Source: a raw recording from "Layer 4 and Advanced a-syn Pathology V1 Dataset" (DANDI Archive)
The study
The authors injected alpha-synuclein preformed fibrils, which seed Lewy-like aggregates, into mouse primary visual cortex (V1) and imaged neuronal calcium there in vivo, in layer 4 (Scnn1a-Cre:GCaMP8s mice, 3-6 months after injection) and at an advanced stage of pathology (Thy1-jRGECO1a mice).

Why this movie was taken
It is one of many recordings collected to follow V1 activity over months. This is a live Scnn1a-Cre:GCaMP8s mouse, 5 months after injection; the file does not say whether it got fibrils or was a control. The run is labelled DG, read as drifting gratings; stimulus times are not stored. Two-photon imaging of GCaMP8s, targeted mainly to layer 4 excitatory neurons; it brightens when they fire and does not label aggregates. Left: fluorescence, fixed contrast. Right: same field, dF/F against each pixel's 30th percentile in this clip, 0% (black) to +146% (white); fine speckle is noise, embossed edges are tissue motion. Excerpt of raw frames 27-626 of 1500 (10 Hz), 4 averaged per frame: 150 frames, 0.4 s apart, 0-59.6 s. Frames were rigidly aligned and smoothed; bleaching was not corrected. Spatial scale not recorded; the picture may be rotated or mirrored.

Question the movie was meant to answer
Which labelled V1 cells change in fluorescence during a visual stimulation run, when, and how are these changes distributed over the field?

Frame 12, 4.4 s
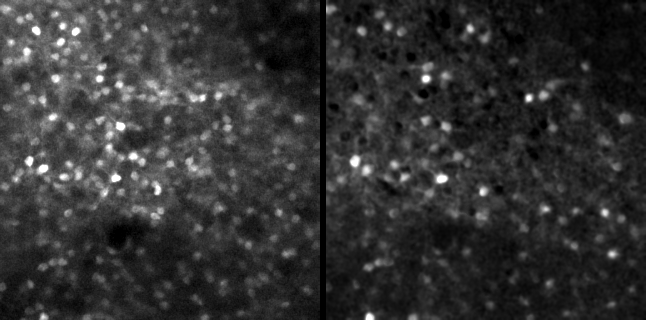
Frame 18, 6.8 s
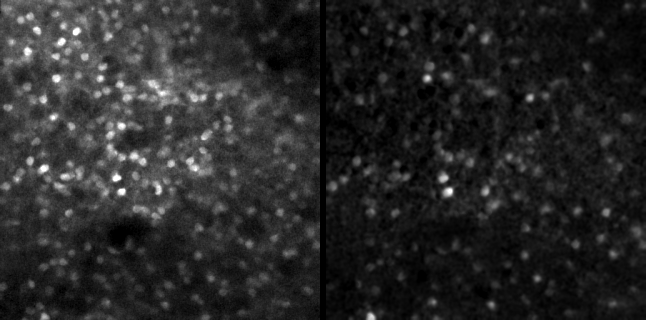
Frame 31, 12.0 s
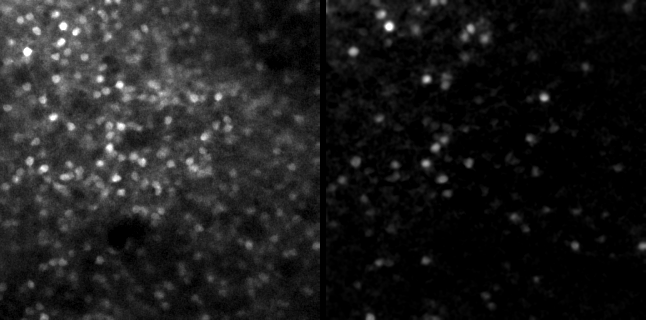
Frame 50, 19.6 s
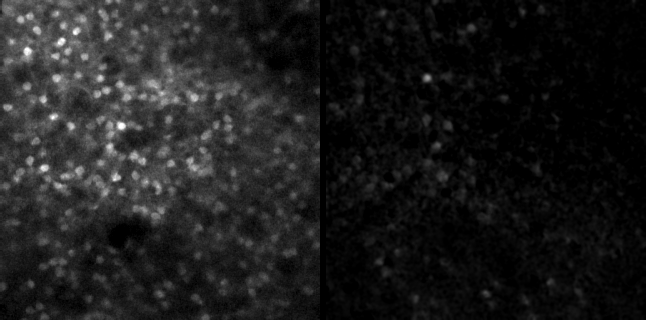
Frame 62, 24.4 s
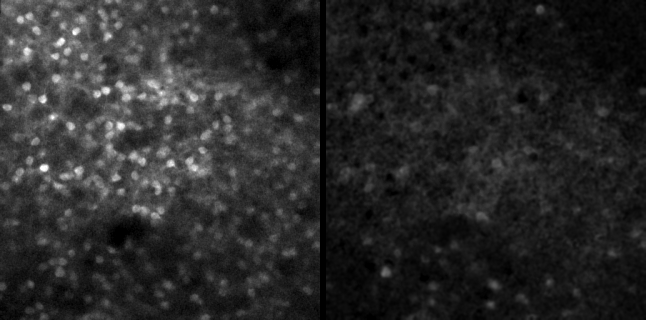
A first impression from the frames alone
Several somata that stay dark during the opening activity form the ensemble of about 30-42 s. At 1.6-4.8 s a few round somata stand out dark within raised neuropil. Close-up positions match cells that later fire strongly. One dark spot at 1.6-4.8 s coincides with the upper soma that is bright from 30 to 39 s. The dark soma just below the initially active upper-left-quadrant neuron coincides with a soma raised at 34-42 s. At least two more dark spots near the top of the close-up match somata raised at 34-37 s. So 'quiet' cells here are not simply unresponsive. They may be held down while the first ensemble fires and be recruited later, as opposite tuning or local inhibition could produce. Slow focal drift could also exchange cells, although the brightest of them switches on within about 1 s, which drift would not readily do.

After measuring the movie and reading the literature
Dark early cells look quiet, not suppressed
Two nerve cells that look dark in the first seconds clearly fire strongly half a minute later, but dark cells as a group were no more likely to do so than other quiet cells, and they look dark mainly because the tissue around them glows brighter.

The causal test of this claim, stimulus times with repeats of the first ensemble, cannot be run on this file, and the group test that can be run does not support it.

What is seen: two cells. The upper cell (y56,x84) and the one just below the first active neuron (y93,x97) are labelled somata, dark in dF/F at 1.6-4.8 s and bright at 30-42 s at the same centroid within half a pixel. The upper switches on within about 1 s near 29 s and is display-saturated until 41 s; the lower rises in steps from 24 s. Other proposed matches are looser.

Dark cells do not make up the later ensemble. Only 7 of 38 late-active cells were dark early. In the quadrant the eye-level impression has some support: 10 of 20 dark cells are later active against about a fifth of all others (p=0.012-0.023). But compared with other early non-responders, using baselines outside both windows, it is 9 of 36 against 11 of 47, and in the field 14 of 79 against 26 of 144. This would miss a modest enrichment: power is 81% only for a true 55%. None of five other movies shows the effect consistently; four show it under one baseline choice and not the other, which marks the measure as baseline-sensitive.

Nor are they shown to be held down. Dark quadrant cells are 8-12% above their quiet raw level early on, while neuropil is about 30% above and even a vessel-like hole brightens by a quarter. A soma that is not firing brightens less than its surroundings and renders black. The uncertain step is subtraction. At coefficients of 0.6-0.7 the upper cell dips 3-11% and the lower 3-4% below 15-24 s; the lower is 22-23% below 45-60 s, when it remains raised; larger coefficients give larger dips. The negative correlation with the first ensemble also appears only after subtraction. Even at large coefficients, cells ranked lowest early are not more active later (p=0.20-1.0).

Drift is unlikely: no step near 30 s in alignment or stable-pixel correlation. The display's whole-clip baseline and zero clipping can exaggerate darkness; the excerpt begins 2.7 s into the run.

The nearest opened paper shows that V1 neuropil responds more strongly than somata and contaminates them; most layer 4 cells respond to some gratings. Ensemble suppression exists when tested causally. No source paper was found. My reading, inferred at about 75%: quiet cells in a glowing surround, two of them recruited later by a cause not tested here.

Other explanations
1. Active suppression below resting rate, then recruitment (the reader's reading). Needs stimulus times, repeats of the first ensemble and spike or demixed signals: none available. For: subtraction dips above; corrected A and B correlate -0.35 and -0.32 with the first ensemble in 0-24 s. Against: raw correlations +0.03 and +0.28; dark cells no closer to early-active cells than other non-responders (26.9 vs 29.4 px, p=0.41); at coefficients 0-0.7 only 0-2 of 297 cells sit in the bottom 10% of their own rest, and at 0.9-1.3 such cells are not enriched later (quadrant 2/9 vs 13/54, 6/17 vs 11/56, 8/32 vs 9/46; p=0.20-1.0). About 7% as a group effect; a small dip in A or B is not excluded.
2. Baseline effect of the display (30th percentile over the clip, including the later activity). For: the quadrant association disappears with outside baselines and non-responder controls; signs flip with baseline choice in other movies. Against: A and B are dark with outside baselines too. Contributory, about 50%.
3. Focal drift exchanging cells. No z-stack. Against: same centroids; shifts under 0.4 px; stable-pixel correlation with the first 4 s falls 0.98 -> 0.96 by 16 s then stays 0.953-0.966, no step near 30 s. About 3% for A and B; slow axial settling in the first 16 s possible.
4. Hemodynamic shadowing (PMC7092962): about 3%; the field and hole brighten here.
5. Fibril pathology: not testable, injection unknown.

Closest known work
Nearest: PMC5519560 (passages opened): V1 neuropil responds more strongly and reliably to gratings than somata, is coherent over at least 200 um and contaminates somata (scale typically 0.6). Same: quiet somata in raised neuropil. Differs: layer 2/3, OGB/GCaMP6s; dark discs not discussed in passages read. Left as new: only that two named cells were dark, then active.
PMC7092962 (passages opened): about 90% of layer 4 cells respond to gratings; weak responders can show negative dF/F from vessel shadowing; contamination 0.35-0.72. Differs: synthetic dye, known stimulus times.
PMC10774145 (passages opened): photoactivated ensembles suppress V1 cells beyond 30 um, the mechanism proposed here. Differs: causal stimulation.
PMC5955878 (passages opened): about 80% of V1 neurons reduce activity during absence seizures, and neuropil is also lower. Differs: here neuropil rises; no seizure evidence.
PMC8643497 (passages opened): cortical two-photon imaging after striatal alpha-synuclein seeding, nine months, neuropil-corrected.
Not opened: PMC5823956 (FISSA neuropil decontamination); PMC7604497 (theory of feature-specific suppression).

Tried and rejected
Tests the claim needs but which cannot be run: stimulus alignment, all 1500 frames, z-stack, repeats of the first ensemble.
Rejected: dark spots as holes or vessels (labelled somata in raw F). Plain brightness dilution is weak (rho -0.05 field; -0.17 quadrant, p=0.08). Contrast-stratified permutation, field: 10 observed vs 7.5-8.7 expected, p=0.17-0.36. Distance to early-active cells: no effect.
Mixed: quadrant Spearman of display darkness with later activity -0.32 to -0.38 (p<=0.001), but -0.003 and -0.05 among non-responders with outside baselines.
Power: with 36 vs 47 cells the quadrant test detects a true 55% vs 23% in 81% of simulations, 45% in 50%, 35% in 19%; a small enrichment would be missed.
Processing: the dF/F panel clips at 0, so dips below baseline cannot be read from it; its baseline uses the whole clip and can deepen darkness; the excerpt starts 2.7 s into the run, so what came before is unseen. Averaging four frames cannot create a 30% field rise or A's switch-on, but it limits onset timing to 0.4 s.

